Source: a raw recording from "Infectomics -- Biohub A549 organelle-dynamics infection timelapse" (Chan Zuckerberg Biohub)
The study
The archive films live A549 human lung adenocarcinoma cells carrying fluorescent reporters, uninfected or infected with Zika or dengue virus, pairing label-free imaging with light-sheet fluorescence. With this marker there are 30 dengue fields (MOI 5; wells C3, C4, D2, D3, D4) and 6 uninfected fields (well C2).

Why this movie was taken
It is one field of that collection, not chosen for what it shows, and is labelled dengue virus, MOI 5. Row C wells look unlike row D whatever their label, so an unrecorded treatment is possible. Left: fluorescence, green = SEC61B (endoplasmic reticulum), magenta = pAL40 (viral infection reporter). From general knowledge, not the record, such flavivirus sensors are anchored in the ER and move into the nucleus once the viral protease cuts them. Right: label-free phase, one plane. 67 frames, 30 min apart, 3 to 36 h after infection (taking the archive's hours post perturbation as the first frame); 0.227 µm per pixel. Fluorescence is a projection that may not span the cells' whole depth, at gamma 0.7 and fixed contrast; the brightest parts can saturate. Bleaching, drift and focus are uncorrected. Fields of one well can overlap.

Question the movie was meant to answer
Over this period, do the ER marker, the infection reporter's level and location, and the cells' shape and number change, and if so, when and in which cells?

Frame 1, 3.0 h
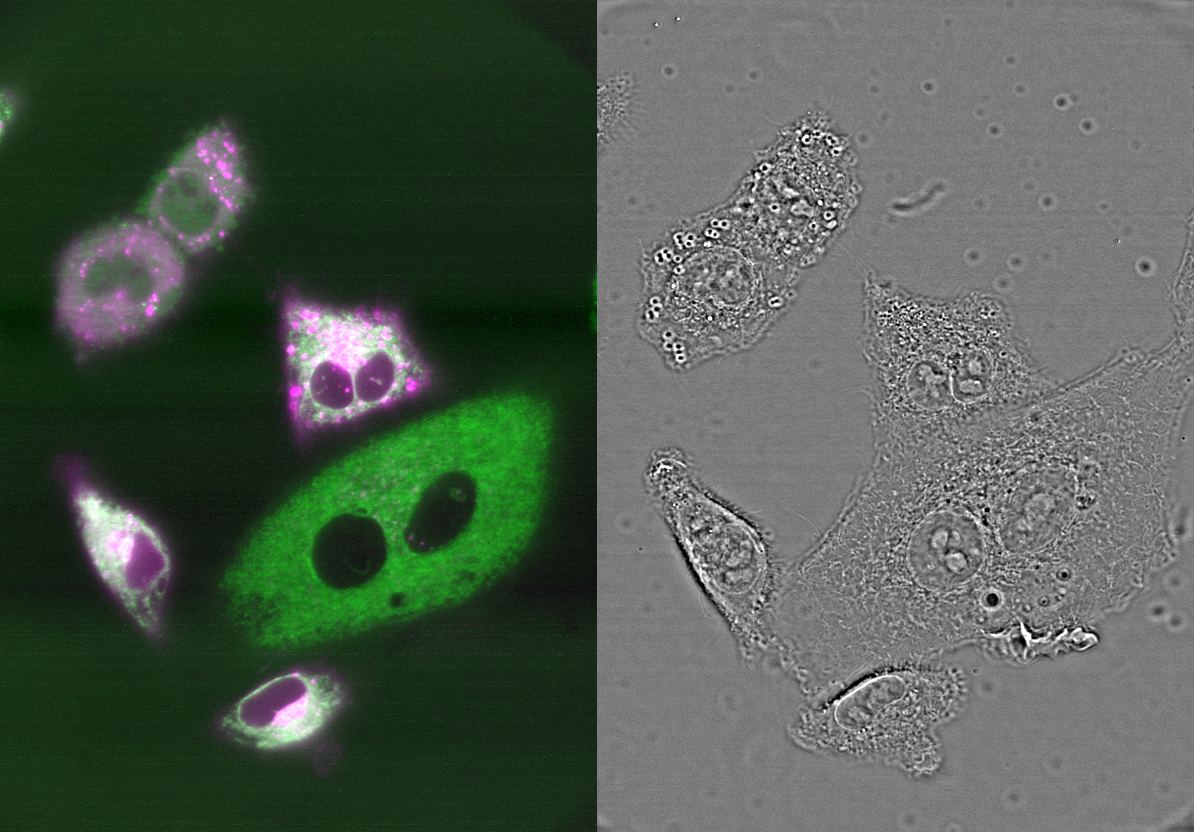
These A549 cells carry two ER-linked reporters. SEC61B, part of the translocon that threads new proteins into the ER, marks the nuclear envelope and the network continuous with it. Dengue translates its polyprotein at this membrane, cuts it partly with its NS2B-3 protease, and remodels the ER into replication sites. If pAL40 works like other flavivirus sensors, it stays on the ER until that protease releases it to the nucleus, so the test is whether nuclear signal rises relative to cytoplasm.

At 3 h the cells already differ widely. A binucleate cell and two slender ones hold strong pAL40 over the SEC61B network, concentrated beside the nucleus, probably in ER or Golgi membranes. Their nuclei carry a fainter, even signal. New viral protease is unlikely to be abundant this early, so this is probably baseline leakage or out-of-focus light, and serves as the reference. A very large, flat binucleate cell has abundant SEC61B but almost no pAL40, so the sensor could miss infection there. The adjoining pair has weak, diffuse SEC61B, punctate pAL40 and many vesicles or droplets in phase, suggesting stress or poor expression. Puncta in the smaller binucleate cell may be lysosomes or aggregates. All remain attached; none shows clear infection yet.

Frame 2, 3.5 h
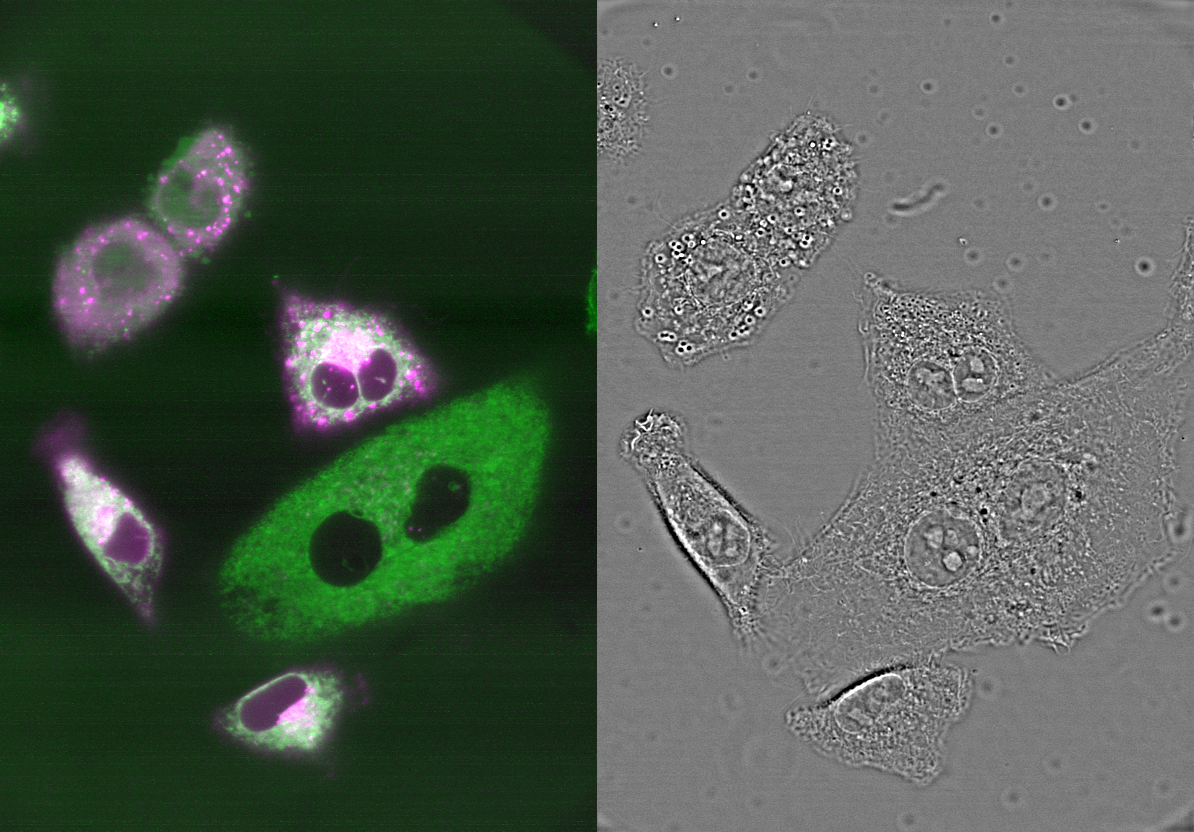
The cells are busy with ordinary motility and membrane traffic, while the infection readout stays flat: nuclear pAL40 has not risen relative to cytoplasm in any cell, as expected if little viral protease exists yet.

The slender cell beside the giant one is migrating away from it. Its ruffled front pushes outward, probably by actin assembly, and the nucleus follows at the rear. This front contains pAL40 but almost no SEC61B, as it did faintly at 3 h, so some sensor probably lies outside the ER, in cytosol or plasma membrane. That weakens the assumption that pAL40 is all ER-anchored and makes even nuclear signal a poor sign of cleavage.

The giant cell's large folded ruffle has flattened, and a nearby vacuole that had excluded SEC61B is gone, perhaps a macropinosome that shrank or fused. In the vesicle-rich pair, vesicles and pAL40 puncta have rearranged, so transport still works despite their stressed look. No cell has divided or detached.

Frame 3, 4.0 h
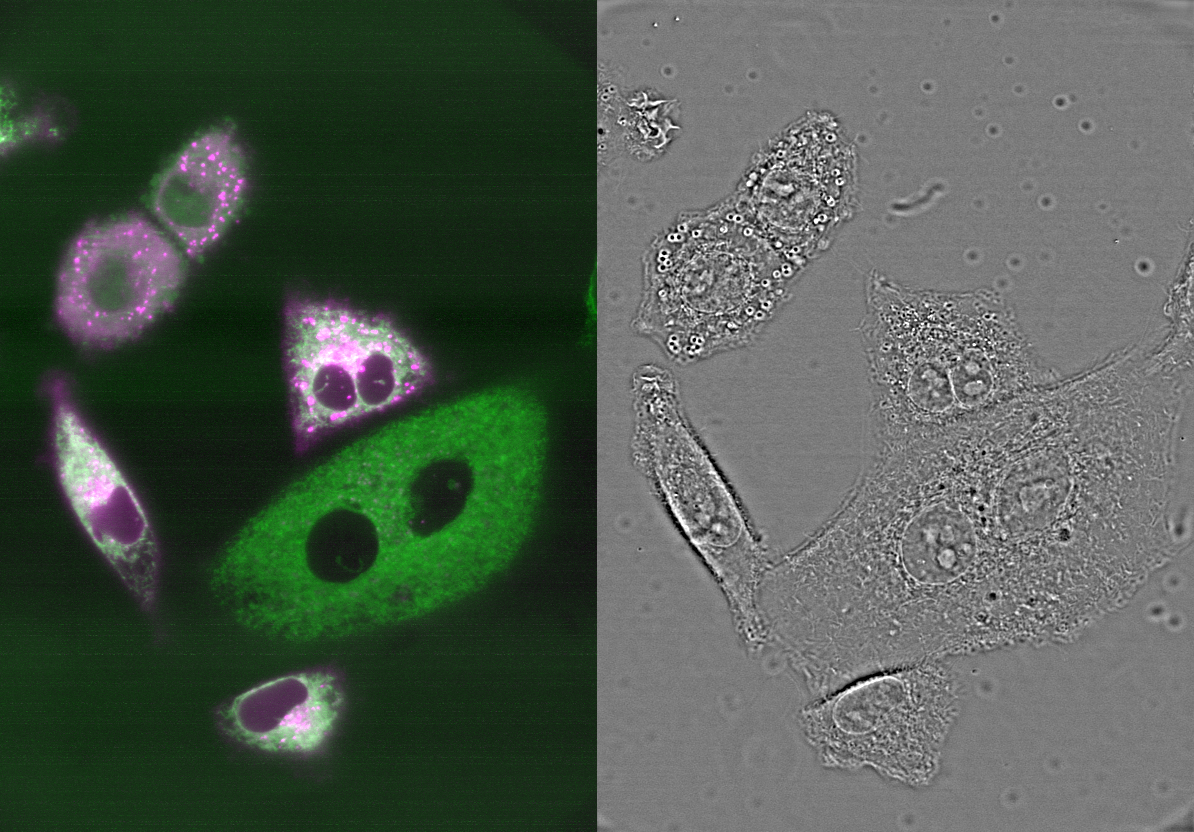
The cells are still moving and shuffling organelles, with no sign of viral protease activity: pAL40 shows no clear nuclear gain over cytoplasm in any cell.

The slender cell is stretching, because its front advances toward the vesicle-rich pair while its tail stays held beside the giant cell. The broad ruffle has narrowed, and SEC61B-marked ER extends behind it, leaving a sparse network in the tail. A cell entering at the field edge also pushes out a ruffled front carrying pAL40 but little SEC61B, supporting a sensor pool outside the ER.

In the vesicle-rich pair, vesicles have shifted toward the margins and pAL40 puncta in the larger cell now partly ring its nucleus, so the two look like separate compartments.

Fine SEC61B threads persist within the nuclear outlines of both binucleate cells, probably nuclear-envelope infoldings. pAL40 spots there may lie in such folds or above the nucleus, so they should not count as cleaved sensor.

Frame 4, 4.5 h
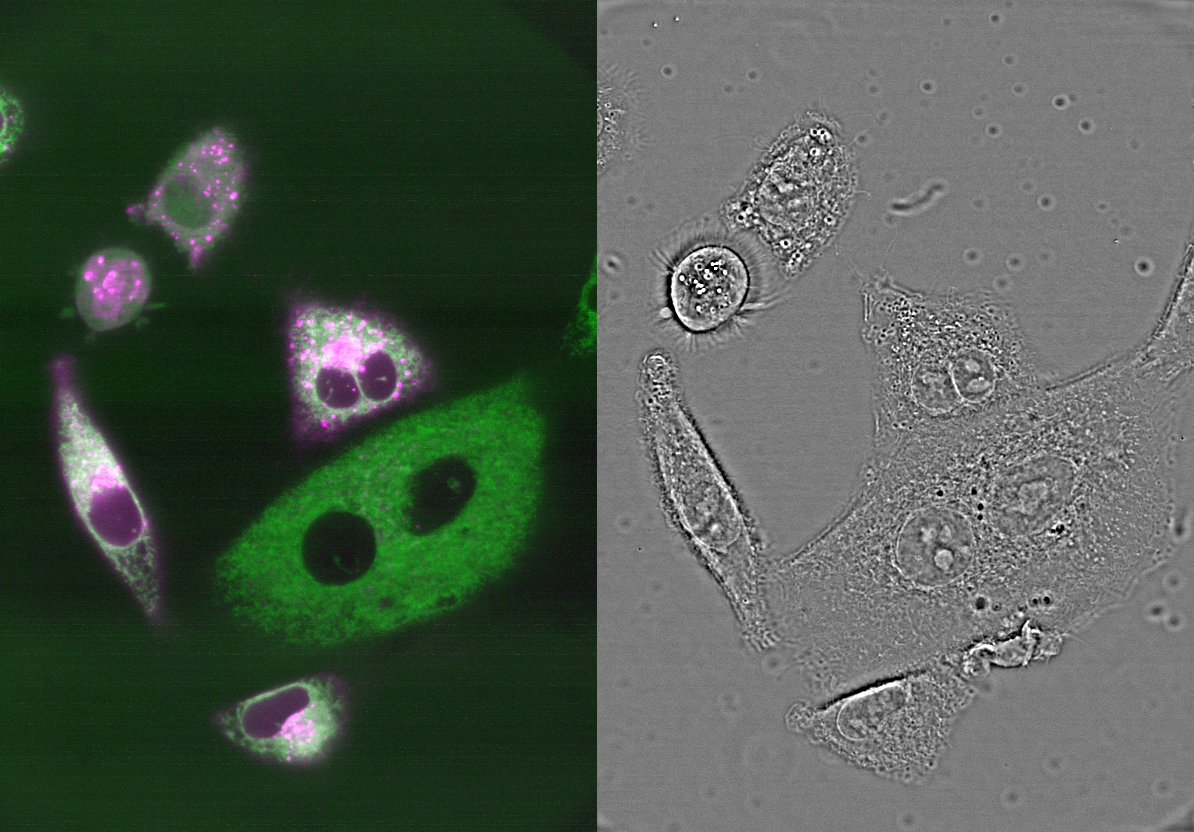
The larger cell of the vesicle-rich pair has rounded up within one interval, pulling away from its partner and leaving a halo of retraction fibres, so it contracted while still anchored to the substrate. Its vesicles and pAL40 puncta have gathered centrally, while diffuse SEC61B extends into a rim with little pAL40, and its nuclear outline is no longer distinct. The smooth contour and fibres suit mitotic rounding, but no chromosome plate is visible and the cell already looked stressed, so early death or detachment remains possible; division or blebbing would decide. Virus-driven killing is unlikely this early.

The giant cell has raised another folded ruffle at its margin, with new vacuoles nearby, supporting repeated macropinocytosis. In the binucleate and slender cells, pAL40 forms a tighter cluster beside the nuclei, probably Golgi or recycling membrane. Nuclear pAL40 shows no clear gain, and the mixed signal in the rounded cell cannot be read as cleavage.

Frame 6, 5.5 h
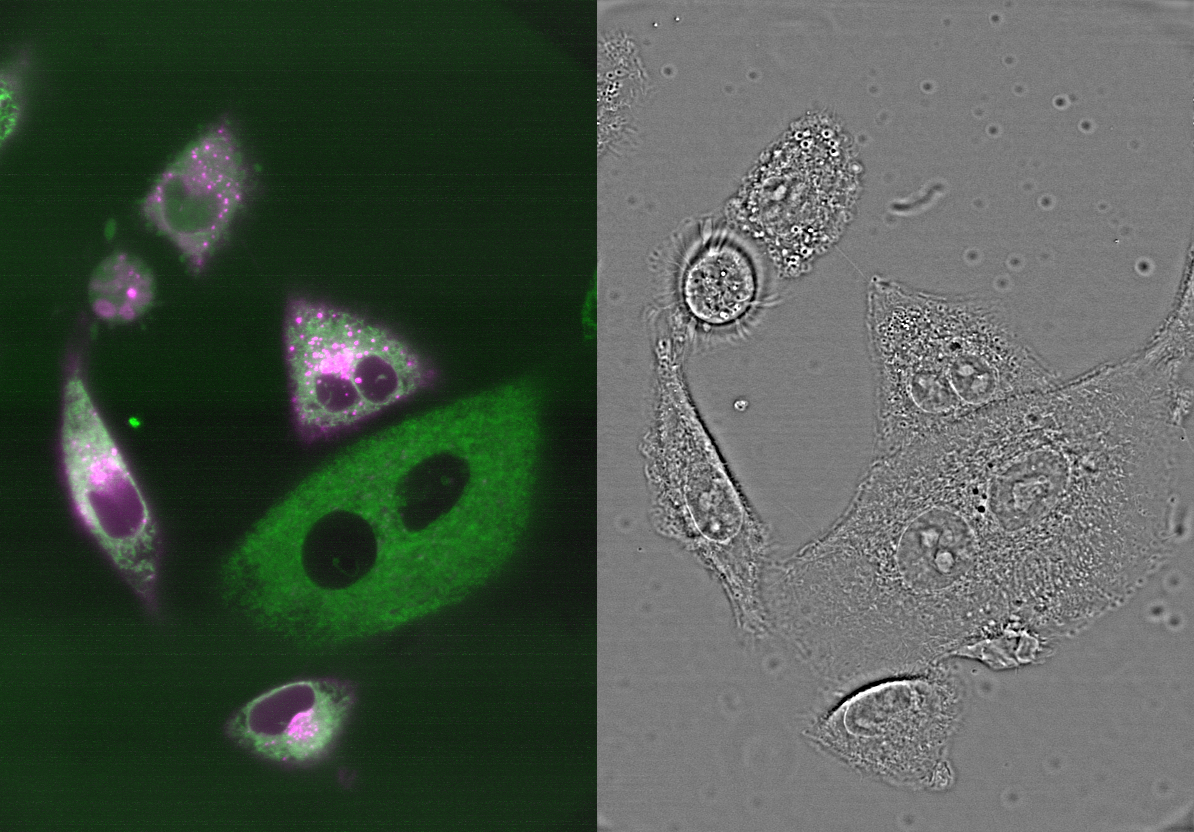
The rounded cell is holding its contracted shape without dividing, blebbing or detaching, so the choice between mitosis and stress stays open: an hour of rounding suits both, and no chromosome plate or furrow is visible. Inside it, the many pAL40 puncta have given way to fewer spots and larger pale patches toward one side, perhaps because vesicles fused or rolled out of focus. A SEC61B-bearing remnant lies between it and its former partner, probably a piece of cytoplasm left on the substrate as it contracted.

The slender cell's front has reached the rounded cell, then thinned while a new ruffled margin spreads along its flank. This resembles contact inhibition, in which touching a neighbour suppresses the front and protrusion shifts elsewhere; its nucleus has hardly moved because its tail still holds.

The giant cell has lost the vacuoles near its ruffle, consistent with macropinosomes shrinking or moving inward. Nuclear pAL40 shows no clear gain over cytoplasm, so viral protease activity remains undetected.

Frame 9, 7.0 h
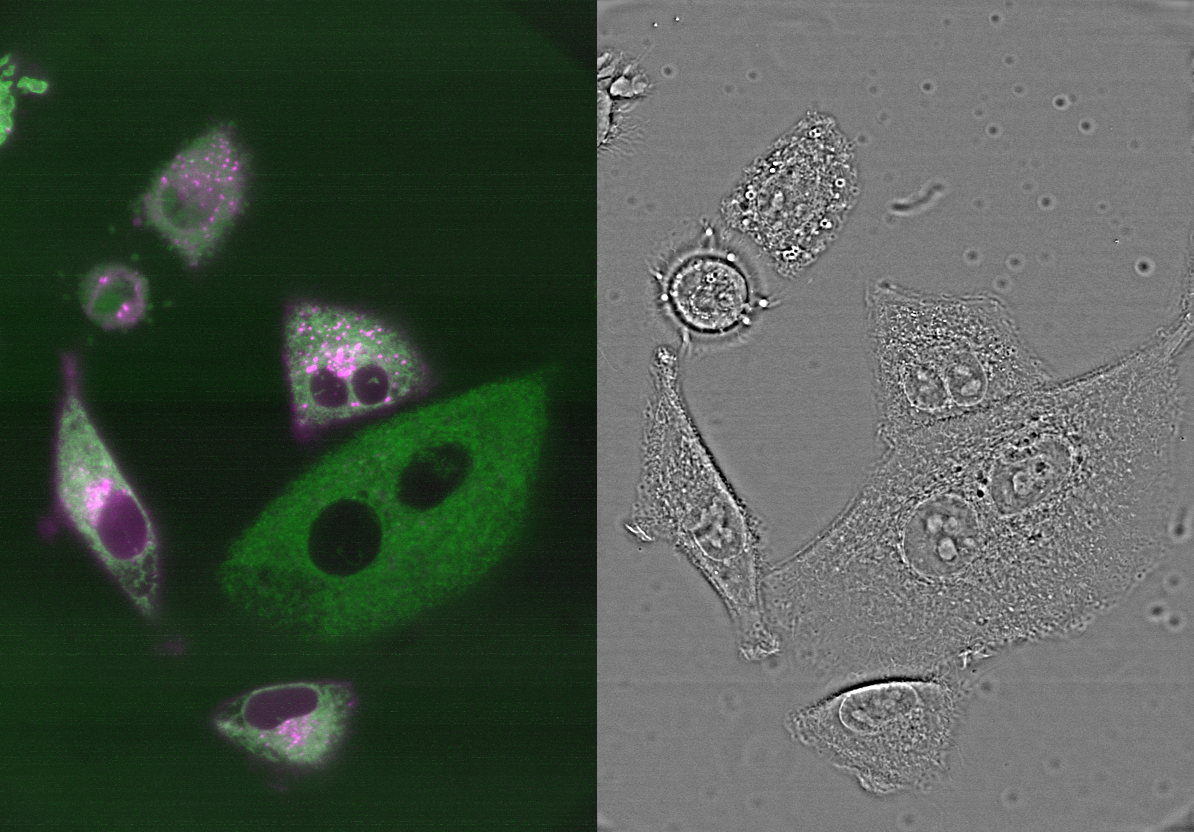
The rounded cell is still round after about 2.5 h, with no visible chromosome plate or furrow. A dark compartment reappears inside it, rimmed by pAL40 and containing diffuse SEC61B signal like its partner's nucleus. It could be an intact nucleus in a stressed cell, or the membrane-poor region around a spindle, so mitosis is not ruled out. The cell remains anchored by retraction fibres, now carrying refractile beads.

The cell at the field edge changed faster: between 6.5 and 7 h it contracted into large blebs filled with bright SEC61B signal. Cortical contraction has probably driven ER-containing cytoplasm outward. The end of a division, a passing contraction or the start of death could each do this, and only part of the cell is visible.

The slender cell briefly withdrew its front, then re-extended it just short of the rounded cell and spread a ruffle along its flank, consistent with contact inhibition. The giant cell lost its basal ruffle by 7 h. pAL40 clusters loosened into scattered puncta in the smaller binucleate cell, but nuclear signal shows no clear gain anywhere, so neither contracted cell can be tied to infection.

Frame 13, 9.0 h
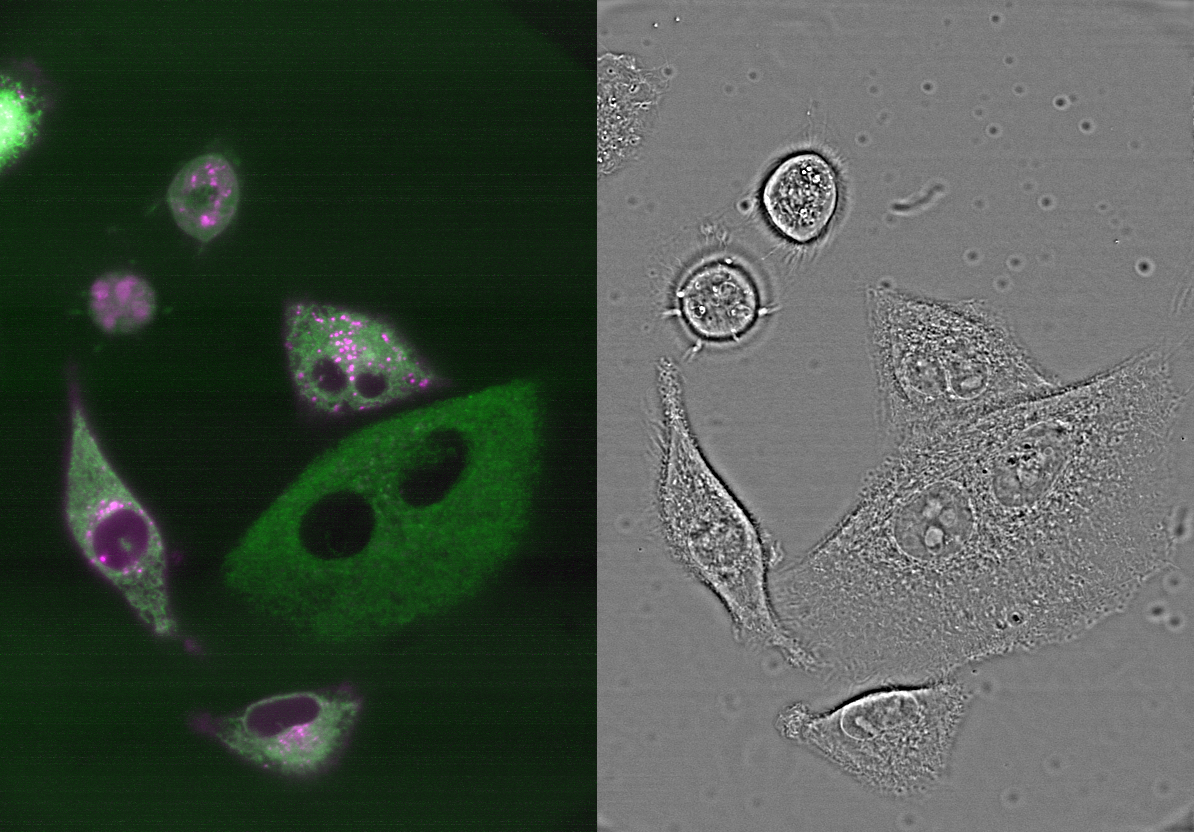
The second cell of the vesicle-rich pair rounded abruptly between 8.5 and 9 h, about 4.5 h after its partner. Its pAL40 puncta gathered around a dark central compartment; without chromosome detail, mitotic entry and shared stress both remain possible. Its partner has stayed round for 4.5 h, long for an ordinary mitosis. The partner's pAL40 alternates between a rim and broad patches from frame to frame, which suggests a mass of vesicles turning through focus rather than nuclear entry.

The edge cell flattened again by 7.5 h, so its blebbing was brief and survivable, as at the end of a division or after a passing contraction. The ER in view is now very bright.

The slender cell lost its flank ruffle and lengthened its tail. Its nucleus-to-cytoplasm pAL40 ratio rises from about 0.4 to 0.6 between 6.5 and 9 h, but only because the cytoplasm dims; the nucleus does not brighten, so this is not cleavage. The giant cell released its far corner between 8 and 8.5 h, probably as adhesions gave way. Both reporters are fading: since 3 h the giant cell has lost about two thirds of its SEC61B signal and the smaller binucleate cell about two thirds of its pAL40. Bleaching or falling expression could each contribute.

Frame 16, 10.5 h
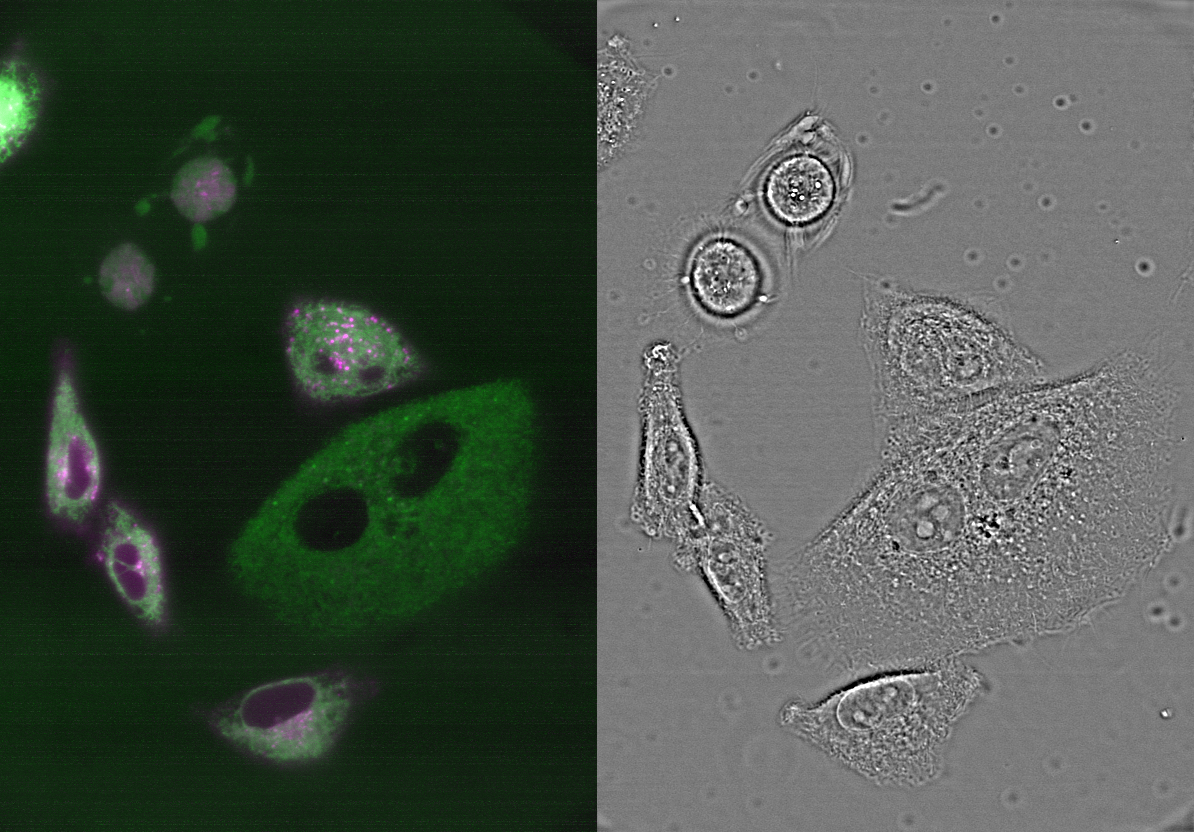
The slender cell has divided, giving the field its first clear mitosis. Between 9 and 9.5 h it rounded on retraction fibres, with SEC61B-marked ER pushed outward around an ER-poor centre, probably the spindle region. By 10 h two daughters had respread, still joined by a refractile midbody-like bridge. In one daughter SEC61B membrane separates two nuclear lobes, through 10.5 h, suggesting a deeply folded nucleus or uneven chromosome segregation. pAL40 fills both daughters' nuclei, but their mother's nucleus already held it, and mitosis mixes nucleus with cytoplasm, so this is not evidence of cleavage.

The second cell of the vesicle-rich pair, round for only about 1.5 h, showed a similar membrane-poor centre at 9.5 and 10 h, so it may be in mitosis too. It has left SEC61B-rich fragments in a thin membranous skirt, probably cytoplasm still attached to the substrate. The first rounded cell, by contrast, has stayed round for 6 h, which suggests mitotic arrest or stress rather than normal division. Both lost bright pAL40 patches by 10.5 h; vesicles turning through focus or lifting out of the imaged depth could explain that. No other cell shows nuclear gain.

